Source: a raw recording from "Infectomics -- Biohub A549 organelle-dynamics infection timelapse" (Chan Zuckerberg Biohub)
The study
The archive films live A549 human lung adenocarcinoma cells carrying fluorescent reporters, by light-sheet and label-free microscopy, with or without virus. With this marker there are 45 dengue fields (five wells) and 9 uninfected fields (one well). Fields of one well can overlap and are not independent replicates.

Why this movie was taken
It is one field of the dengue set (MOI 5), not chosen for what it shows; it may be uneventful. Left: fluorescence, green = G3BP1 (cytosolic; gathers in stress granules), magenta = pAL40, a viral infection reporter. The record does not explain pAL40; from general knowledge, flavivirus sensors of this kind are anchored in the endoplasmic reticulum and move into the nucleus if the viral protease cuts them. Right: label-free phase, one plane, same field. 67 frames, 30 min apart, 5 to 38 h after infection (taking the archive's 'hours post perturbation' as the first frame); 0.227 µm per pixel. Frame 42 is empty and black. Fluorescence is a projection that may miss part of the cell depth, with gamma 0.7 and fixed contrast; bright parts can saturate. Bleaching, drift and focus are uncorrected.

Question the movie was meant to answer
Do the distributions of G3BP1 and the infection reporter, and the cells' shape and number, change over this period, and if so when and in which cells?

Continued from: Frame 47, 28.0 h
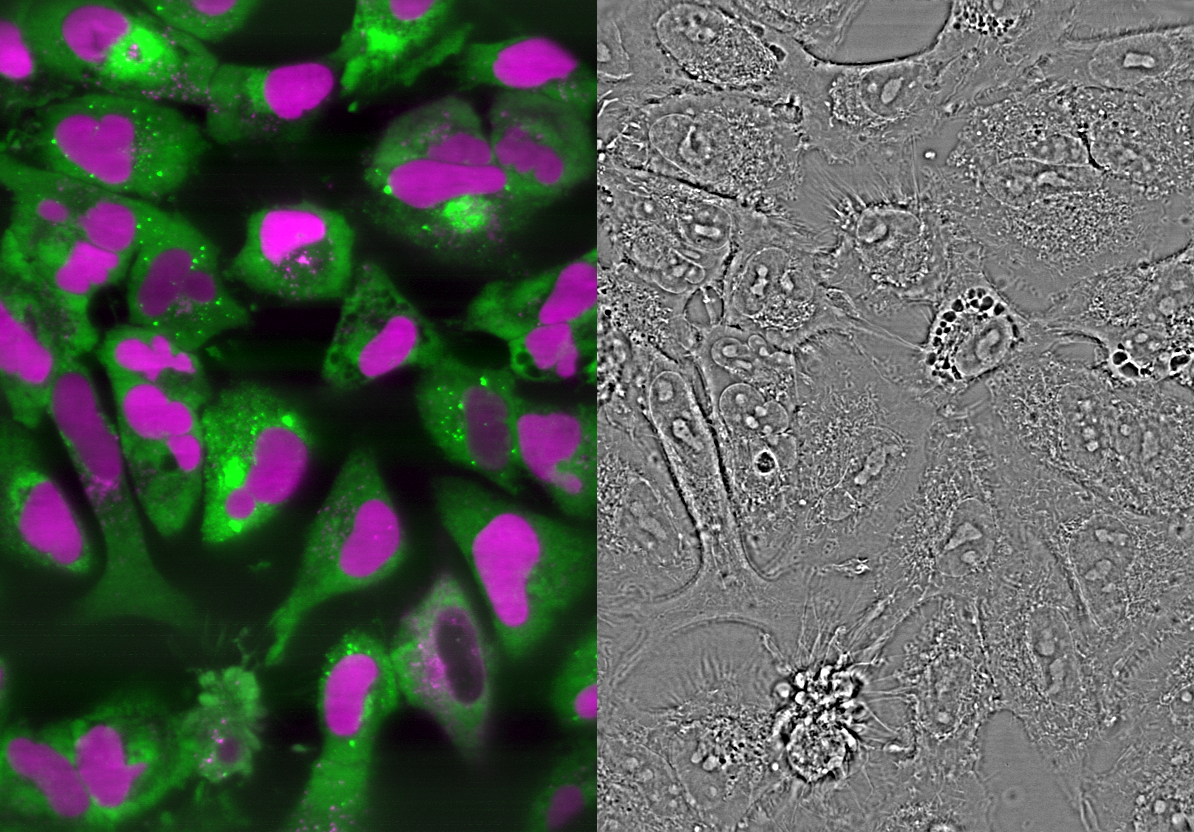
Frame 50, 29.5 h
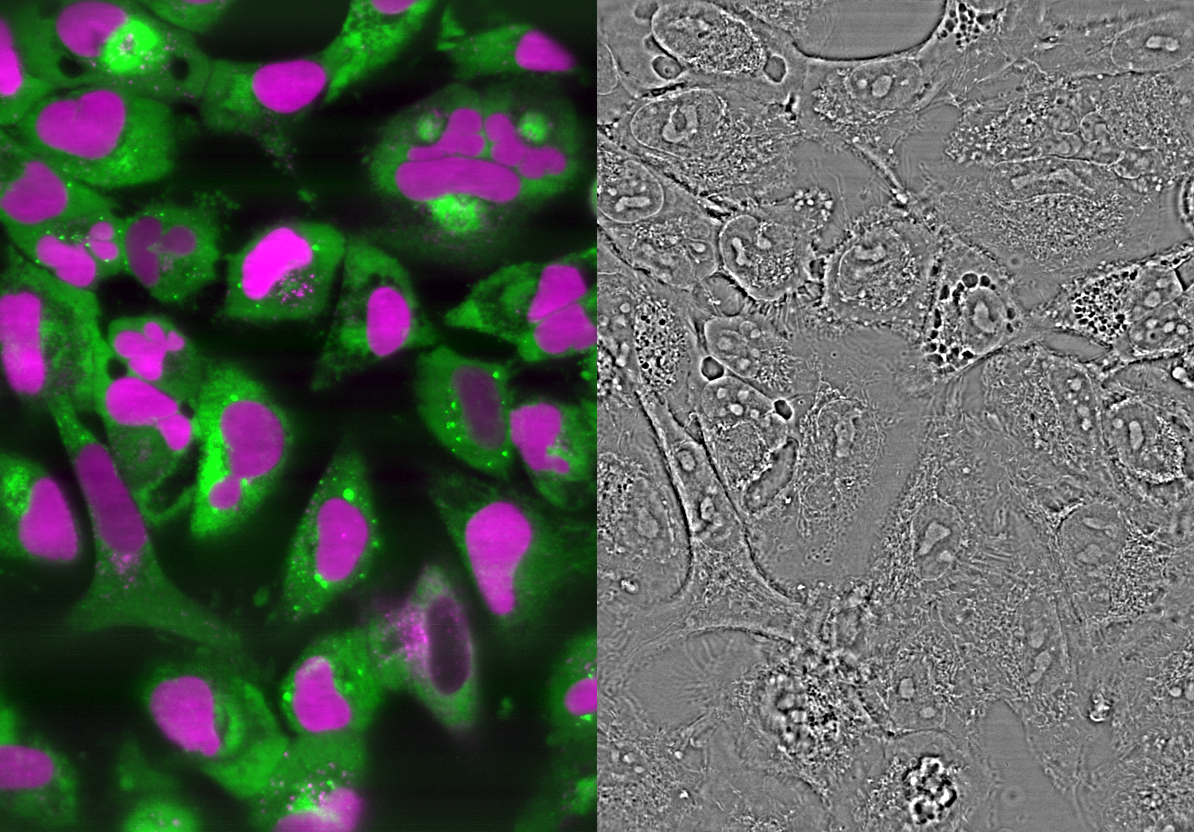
A stress response switches on for the second time in one cell, the repeat cycle missing until now. The upper cell of the former stacked pair formed granules at 20.0 h and lost them by 22.5 h; its G3BP1 then stays diffuse through 29.0 h and gathers into about 18 granules around the nucleus by 29.5 h, as its tail withdraws. Abrupt translation arrest after a long recovery, perhaps PKR acting against an eIF2α phosphatase, would do this. The micronucleated cell's large body meanwhile softens into a diffuse perinuclear patch and its small granules thin, and the uppermost cluster cell largely returns to diffuse G3BP1, so granule timing stays cell-autonomous.

The blebbing cell probably completes its death: its G3BP1 fades to fragments by 29.0 h, with only granular debris left in phase. A positive neighbour migrates into the vacated space.

Vacuolation spreads to the lobed-nucleus cell, whose cytoplasm opens into a G3BP1-free cavity from 29.0 h, although a gap between cells is possible. Large cavities also flank an upper-left cell at 28.5 to 29.0 h and have already shrunk by 29.5 h. The right-hand neighbour now holds smaller, more numerous vacuoles.

The new upper-right daughters refill their irregular nuclei with pAL40; the spindle-shaped daughter still largely excludes it.

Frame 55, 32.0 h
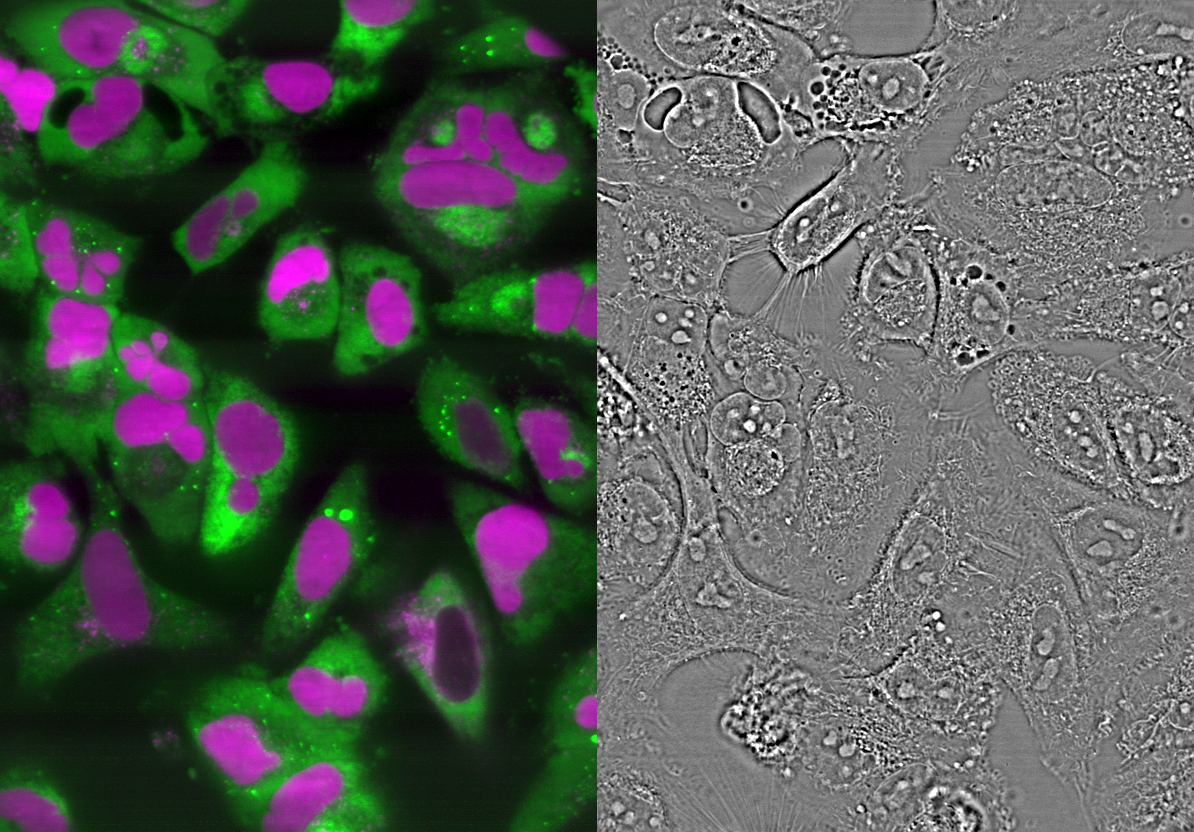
Vacuolation turns out to be dynamic and partly reversible. In the upper-left cluster, a pAL40-positive cell goes from smooth cytoplasm at 30.5 h to several G3BP1-free vacuoles at 31.0 h. By 32.0 h two large crescents press on its intact nucleus, probably through fusion and fluid uptake. The upper-middle cell fills with small vacuoles by 30.5 h. Meanwhile the lobed-nucleus cell's cavities close by 30.5 h, and the central triangular cell and right-hand neighbour lose many of theirs. Such recovery suggests swollen endosomes or macropinosomes more than terminal ER swelling, though the membranes are unlabelled.

Stress granules also remodel: in the upper cell of the former stacked pair, now elongated, the many perinuclear G3BP1 granules of its second episode give way to two large bodies and a few small ones, by fusion, dissolution or both. The weakly positive lobed-nucleus cell loses its fine foci, then narrows on retraction fibres; its intact nuclei indicate migration, not mitosis.

The spindle-shaped daughter still largely excludes pAL40; no cell clearly divides or dies.

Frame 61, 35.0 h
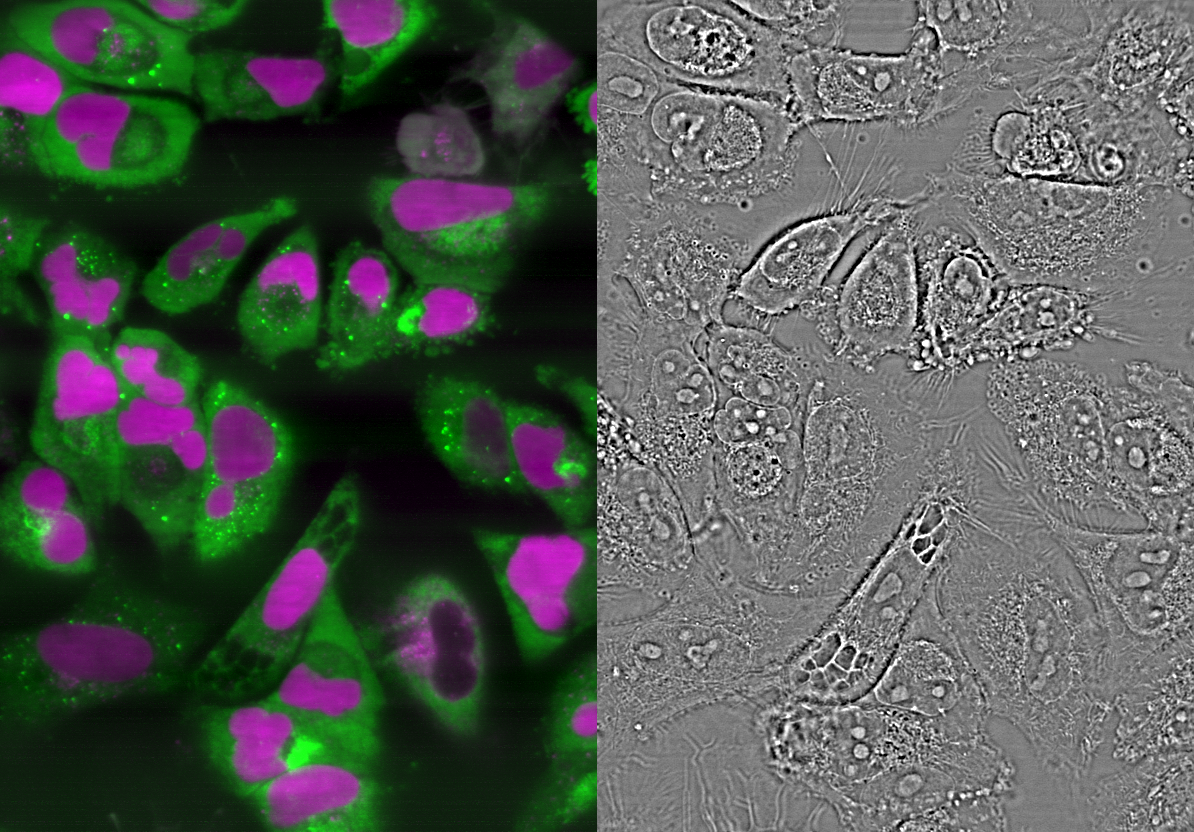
Cell death now reaches the upper-right group, taking both recent daughters in turn. The right-hand one collapses between 33.0 and 33.5 h, leaving a small round remnant; the left-hand one pulls into a small angular body at 34.0 h, then loses G3BP1 and nuclear pAL40 by 34.5 h and bulges a large bleb, while the large nucleus below stays intact. A positive neighbour then abruptly loses most signal from both reporters between 34.5 and 35.0 h, and probably its membrane is failing. Infection could contribute to all three losses, faulty division to the daughters'.

Stress granules keep cycling. The elongated central cell dissolves its two large G3BP1 bodies by 32.5 h, so even coarsened granules are reversible. From 34.0 h it packs both ends with vacuoles, and G3BP1 is left only in thin partitions between them. The micronucleated cell holds mostly diffuse G3BP1 through 34.5 h, then forms many granules by 35.0 h, its own second episode after the one that began at 24.5 h, consistent with another sudden translation arrest. The upper-left cell's crescent vacuoles collapse by 33.0 h.

A right-hand positive cell retracts its process, contracts against the triangular cell, and both begin to bleb. The spindle-shaped daughter still excludes pAL40.

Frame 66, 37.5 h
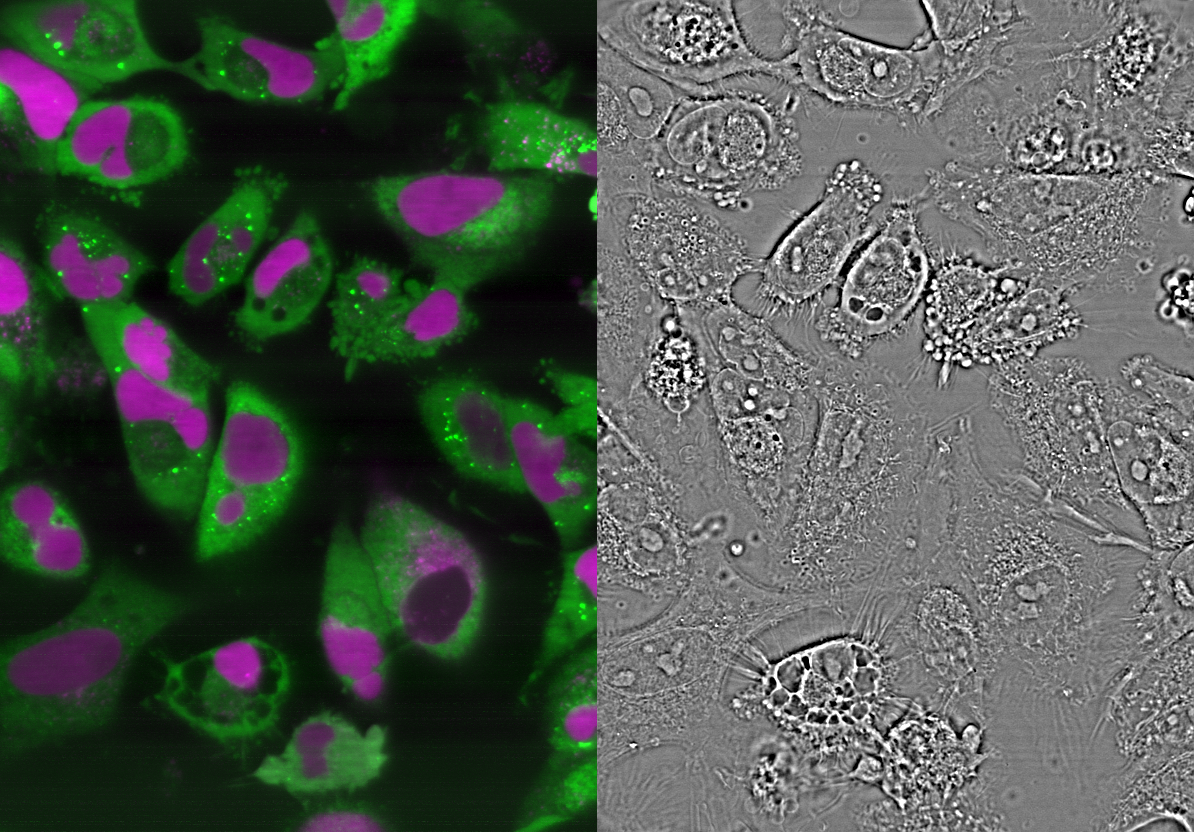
Death accelerates among pAL40-positive cells. The large-nucleus cell left of the lobed-nucleus cell is spread at 35.0 h, pulls in sharply by 35.5 h and loses most G3BP1 and nuclear pAL40 by 36.0 h, leaving granular remains. Contraction followed by loss of soluble protein suggests membrane failure, perhaps secondary to apoptosis or another lytic death. A bottom cell contracts by 37.0 h and its nuclear pAL40 fades by 37.5 h, so it may be following the same course. The upper-right cell that lost signal earlier is now faint debris, supporting death.

Contraction alone is not death, though. The cell with the crescent-shaped nucleus rounds up at 36.0 h and its nuclear pAL40 dims, yet by 36.5 h it has respread and regained the signal, so that dimming was probably thickness or focus; it gains vacuoles at one end by 37.0 h. The central triangular cell and its right-hand neighbour keep blebbing side by side. The elongated vacuolated cell withdraws both ends by 36.5 h and rounds around enlarged vacuoles, yet keeps its nuclear reporter, so its membrane probably still holds.

Stress granules stay asynchronous: they thin in the micronucleated cell, vanish in the broad lower-left cell and appear in the weakly positive upper-middle cell. The spindle-shaped daughter survives, still largely excluding pAL40.

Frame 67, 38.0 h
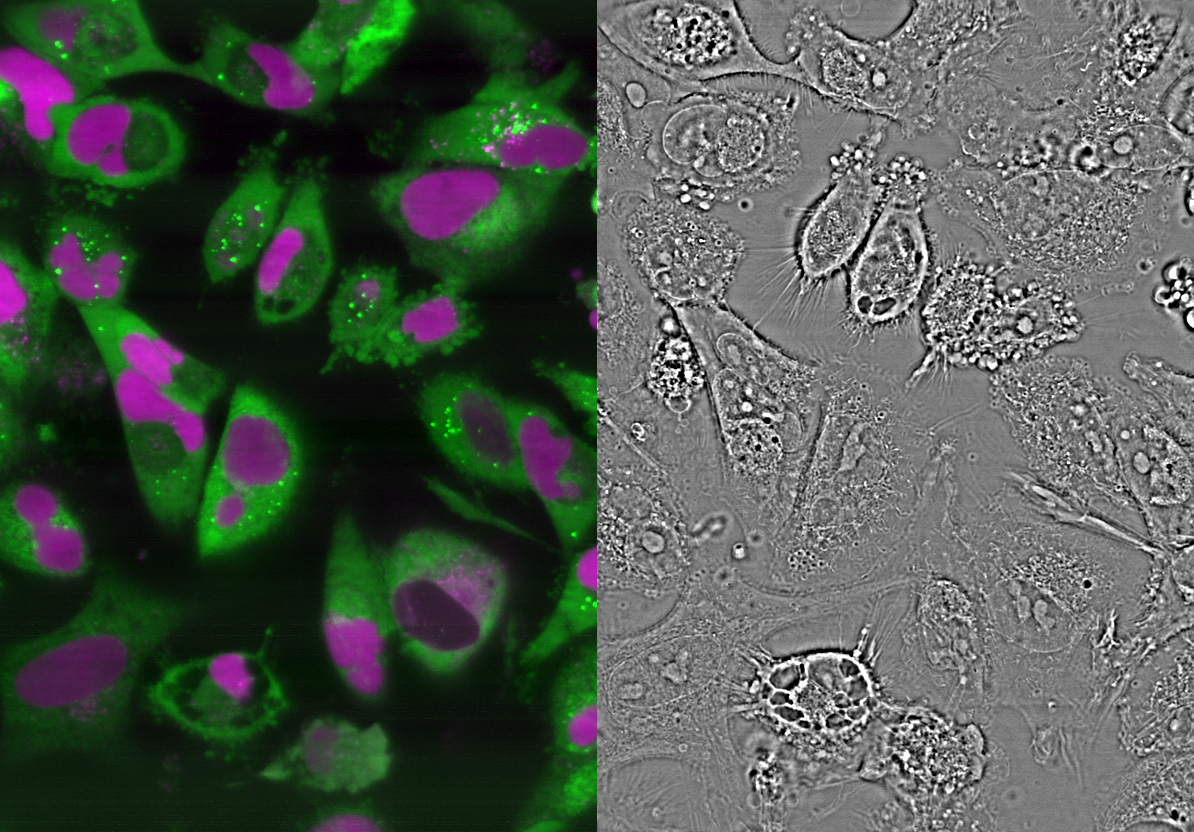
At the last time point, loss of nuclear pAL40 continues in several stressed cells. The bottom cell loses more nuclear reporter and its G3BP1 is thin and uneven, supporting a failing membrane. The weakly positive upper-middle cell draws in on retraction fibres and its nuclear lobes dim sharply, yet its G3BP1 granules and cytosolic pool persist. That could be a leaky nuclear envelope, or thickness and focus, as in the neighbour that dimmed and recovered at 36.0 to 36.5 h; the persisting granules argue against mitosis, and death is not established. In the blebbing pair, the left, formerly triangular cell's nucleus also dims while granules remain.

The vacuolated cell still holds its nuclear reporter, so it has probably not lysed. The crescent-nucleus cell narrows, with its vacuoles pressed to one end, and a positive cell carrying G3BP1 foci and pAL40 puncta moves in at upper right.

The spindle-shaped daughter still largely excludes pAL40. By 38 h, then, probable protease activity is widespread, but granules, vacuoles and death remain cell-specific. Uninfected fields of the same experiment keep pAL40 out of nuclei to 38 h, so dengue very probably drives the reporter switch; it is a likely but less tested cause of the rest.

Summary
PAL40 behaves like a protease sensor: it is cytoplasmic and punctate while intact, then probably soluble and imported into nuclei once cut. At 5 h nearly all nuclei exclude it. It fills several intact nuclei between 9.5 and 11.5 h and most by 15.5 h: the median nucleus-to-cytoplasm ratio rises from about 0.6 at 5 h to 1.5 at 11.5 h and 8 at 21 h. In three uninfected fields of one well it stays near or below 1 to 38 h, and two dengue fields from other wells switch at about the same time. When positive cells divide (from 14 h), the reporter disperses with envelope breakdown and refills the daughters' nuclei; a dark cell's daughters re-form dark nuclei.

G3BP1 remains largely diffuse long after this switch. Convincing stress granules form in one positive cell at 20 h, dissolve by 22.5 h and return in that same cell from 29.5 to 32 h. Its micronucleated neighbour condenses at 24.5 h, recovers, and condenses again at 35 h. Other cells follow their own timing, suggesting that translation arrest and recovery are controlled cell by cell, perhaps through PKR and eIF2α phosphatase. Vacuoles swell and partly collapse from about 27.5 h. Probable deaths begin at 25 h and become more frequent after 33 h, some with loss of soluble reporter, while neighbours keep migrating.

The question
Largely yes. Both reporters redistribute, in different patterns. pAL40 enters nuclei from about 10 h (compare 5.0 and 11.5 h); over nine in ten measured nuclei are positive at 21 h. G3BP1 forms convincing granules in only a subset of cells, mostly positive ones, from 20 h (21.0, 29.5 and 38.0 h), with briefer candidates from about 13.5 h. Shape changes include mitotic rounding to 27.5 h, then vacuoles and blebbing (28.0 and 38.0 h). The field becomes more crowded by 21 h through division and probably migration, then loses individual cells; no full count was made. The uninfected fields make dengue the likely cause of the reporter switch. In the control frames examined I saw no comparable granules, heavy vacuolation or wave of death, whereas the other dengue fields show granules and dying cells; but an automatic spot count did not separate the conditions, the controls come from one well, and those effects were not scored. pAL40's design is undocumented, and bleaching and a limited imaged depth affect intensity.

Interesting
1. Granules cycle, and similarly positive neighbours differ. Two cells each show two episodes, with onsets 9.5 and 10.5 h apart, far slower than the roughly two hours the best-tracked episodes last. This could reflect fluctuating PKR and phosphatase activity, with viral suppression incomplete: dengue is usually listed as an inhibitor of granules (PMC6513825). I am confident of the repeats, but not of their cause. Tracking single cells with PKR knockout, ISRIB (which makes translation insensitive to eIF2α phosphorylation) and translation labelling, against uninfected cells, would test it.

2. The spindle-shaped daughter of a dark cell still largely excludes pAL40 at 38 h among positive neighbours. It could be uninfected, have restricted the virus, or carry an uncleavable reporter. The exclusion is clear, and it looks like an uninfected control cell; the reason is unknown. Staining for viral RNA and NS3 after imaging, plus an interferon-response reporter, would separate these.

3. Large G3BP1-free vacuoles form and partly collapse, and one heavily vacuolated cell keeps its nuclear reporter. Swollen endosomes or macropinosomes seem likelier than terminal ER swelling, with low to moderate confidence. Dextran uptake, Rab5/LAMP1 and ER markers, and PIKfyve or macropinocytosis perturbation could identify them, with uninfected controls for imaging stress.

